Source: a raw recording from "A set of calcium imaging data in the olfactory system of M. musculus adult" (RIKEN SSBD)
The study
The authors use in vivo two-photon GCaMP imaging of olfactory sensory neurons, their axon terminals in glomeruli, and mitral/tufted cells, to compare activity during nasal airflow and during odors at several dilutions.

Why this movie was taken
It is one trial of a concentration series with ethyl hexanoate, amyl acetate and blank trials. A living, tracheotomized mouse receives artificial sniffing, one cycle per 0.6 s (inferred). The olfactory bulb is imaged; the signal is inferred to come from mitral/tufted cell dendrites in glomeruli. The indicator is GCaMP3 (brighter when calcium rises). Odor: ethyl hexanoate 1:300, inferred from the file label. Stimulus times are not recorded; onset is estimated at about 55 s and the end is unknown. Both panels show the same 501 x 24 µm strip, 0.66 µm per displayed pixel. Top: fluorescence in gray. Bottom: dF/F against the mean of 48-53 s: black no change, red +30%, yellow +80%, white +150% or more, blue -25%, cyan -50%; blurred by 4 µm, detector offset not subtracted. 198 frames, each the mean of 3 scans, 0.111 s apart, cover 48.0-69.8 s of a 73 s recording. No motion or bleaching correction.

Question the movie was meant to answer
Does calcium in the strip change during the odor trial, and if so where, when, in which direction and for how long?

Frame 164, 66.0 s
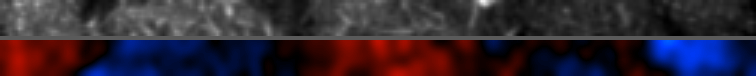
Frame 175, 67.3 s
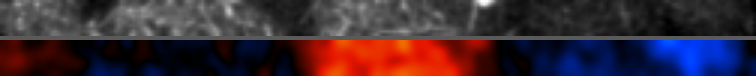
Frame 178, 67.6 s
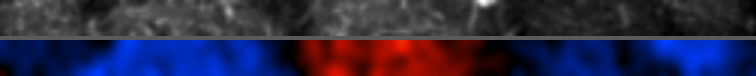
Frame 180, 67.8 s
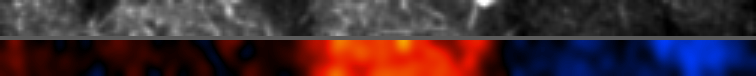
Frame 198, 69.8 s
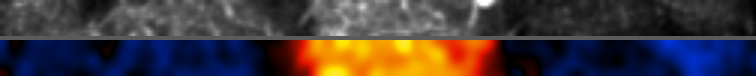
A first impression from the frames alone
The first odor responder fades, falls silent, then revives in growing sniff-locked pulses after the other odor-driven glomeruli have ended. Seen: middle tufts stay 3-6% below their mean to 65.3 s, then pulse with each breath to about 13, 25, 35, 44, 53 and 65% by 69.8 s, on a rising floor. The second and far-end glomeruli stay below baseline. Before odor the middle tufts followed airflow by only about 3%, so ordinary airflow does not explain this. Inference: possibilities are recovery from adaptation or depolarization block under residual odor, post-odor rebound, or a mechanical (airflow) response strongly enhanced by the preceding odor. The third would be the most novel. The earlier summary reports late revivals in other odor trials and none in the blank; those trials are not shown here.

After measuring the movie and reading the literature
A faded smell-map unit revives after the odor
In one mouse, a patch of nerve endings in the olfactory bulb that answered an odor faded, then pulsed with each artificial breath more strongly than before the odor, in all four odor trials opened but not in the one trial without odor; what causes this was not tested.

One limit comes first: the tests that would settle the cause (odor detector, clean-air flush, sniffing stop, sensory-axon imaging, repeats) cannot be run on these files, and everything below is one glomerulus in one mouse with one blank.

What is seen. The first glomerulus to answer ethyl hexanoate 1:300 peaks near 105%, then fades to about 6% by 61 s. From 63.5 to 65.3 s it sits 2-6% below its pre-odor mean. It then pulses with each artificial sniff, peaks climbing from 3 to 65% on a rising floor when the excerpt ends. The gray panel agrees; motion, saturation and repeated frames do not explain it, and averaging or blur could blunt but not create it. The first reader's description holds, except that the right glomerulus' tail overlaps the first weak pulses.

The late revival appears in 4 of 4 odor trials and 0 of 1 blank: after 66 s every sniff window exceeds the pre-odor maximum with odor (30 of 30 in each), none in the blank. A quiet gap precedes it in 3 of 4; amyl acetate has none. The far-right glomerulus loses sniff following in 4 of 4 odor trials, the right one in 3 of 4.

What drives it is inferred. At 1:8100 the glomerulus was still active at apparent odor end, fell to -13%, then grew for about 4 s; washing-out odor should give shrinking pulses. The active map also differs from that under weak odor. I favour post-odor rebound of sniff-driven excitation (about 50%).

Several measurements go against a simple version. Revival timing is closer to the airflow lag than to the odor lag in 4 of 4, yet differs measurably from the airflow lag in 4 of 4, and not in one direction. Delay does not follow dose. Amyl acetate revives partly before the apparent odor end, as release from block would. Baseline modulation varies between trials, and at 1:8100 the gain is only 1.6-fold. One glomerulus in the blank also shifted without odor. Residual odor with recovery from adaptation or block therefore stays nearly as likely (about 43%). An enhanced response to airflow itself is possible, not shown.

The nearest paper I opened reports OFF responses and rebound after inhibition in juxtaglomerular neurons. What remains new is the sequence in a glomerulus excited at onset: fade, then sniff-locked revival. The probable source paper (Iwata et al. 2017, from recall) could not be read and may plot these trials; the literature search was limited.

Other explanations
1. Residual odor with recovery from adaptation or depolarization block: about 43%. FOR: fastest and deepest silencing at 1:300; a tail in the right glomerulus to about 66 s; Aa 1:300 sniff peaks creep from 10 to 21% during odor and surge at 62 s, as in release from block; lag shifts later with weaker odor; C is among the first responders, so it may sense traces that others miss. AGAINST: the 1:8100 dip and regrowth with no earlier silence; edge strip, as fast and nearly as responsive, hardly returns at 1:300; elevated to the movie's end in 4 of 4. Not excluded. Needed: odor detector, clean-air flush.

2. Second odor pulse or valve leak: about 3%. AGAINST: gradual growth, edge strip and right glomerulus not re-driven, different start times.

3. Spontaneous state change: about 3%. FOR: baseline modulation of C varies between trials; the far-right glomerulus in the blank dips by about 12% at 56-62 s with no odor, so unprompted shifts do occur. AGAINST: revival in 4 of 4 odor trials, 0 of 1 blank. One blank is weak control.

4. Motion, focus, projection, averaging or display: about 1%. The excerpt ends at 69.8 s, so how long the revival lasts is unknown; each frame averages 3 scans (0.111 s), which can blunt pulses and limits lag precision but cannot create seconds-long growth; the 4 µm blur is far below the glomerulus width; undersubtracted offset shrinks percentages; no projection is stated. Lateral drift reaches 1.2 px in Aa 1:300. A slow depth change is disfavoured because neighbours differ in direction and the pulses are sniff-locked. The blank is a slightly different view (12 px, 3 px, correlation 0.91), though its other glomeruli follow airflow normally.

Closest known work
NEAREST, opened: PMC3578271: mouse juxtaglomerular neurons in vivo show OFF responses, and 4 of 7 odor-inhibited cells fired above baseline after offset. Same: post-odor excitation and rebound. What is left as new: a glomerulus excited at onset that fades and then revives over seconds in sniff-locked pulses above its earlier airflow response (4 of 4 odor trials, one glomerulus, one mouse).

PMC6397952 (passages): some mitral/tufted cells signal concentration decrements sniff by sniff. Differs: no silent gap or slow growth in the passages read.

PMC8059884 (passages): diverse glutamate input to mitral/tufted dendrites, some slow or outlasting odor. Differs: no revival after silence in the passages read.

PMC3610170 (passages): glomerular calcium habituates; apparent offset responses in awake mice follow sniff bursts. Differs: sniffing here stays at 1.665 Hz.

PMC4585128 (passages): a 30 s odor reduces later responses for minutes by peripheral adaptation; opposite direction.

PMC7378796 (passages): sniff locking without odor, partly mechanosensory. Differs: no post-odor gain change in the passages read.

Opened without a relevant match: PMC11908152, PMC5890244, PMC7335155, PMC13116878. Not available: PMC3098702.

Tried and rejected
- Drift, repeated frames, saturation, color-map error: checked, not the cause.
- 'Every odor trial goes silent first': rejected, 3 of 4.
- 'Other glomeruli lose airflow following' as a general rule: rejected, right glomerulus unchanged in amyl acetate.
- Delay ordered by dose: rejected.
- Sniff phase as a clean separator of airflow from odor: not decisive.
- Replay of the low-dose map: patterns differ, not decisive because doses below 1:8100 were not available.
- Lasting carry-over: Ehx 1:900, one file number after 1:300, starts with C amplitude 2.7%, so any gain change has gone if file order is trial order.
- A guessed further trial was not in the list; one motion script failed and was rerun; search quota ended before the mitral rebound query.

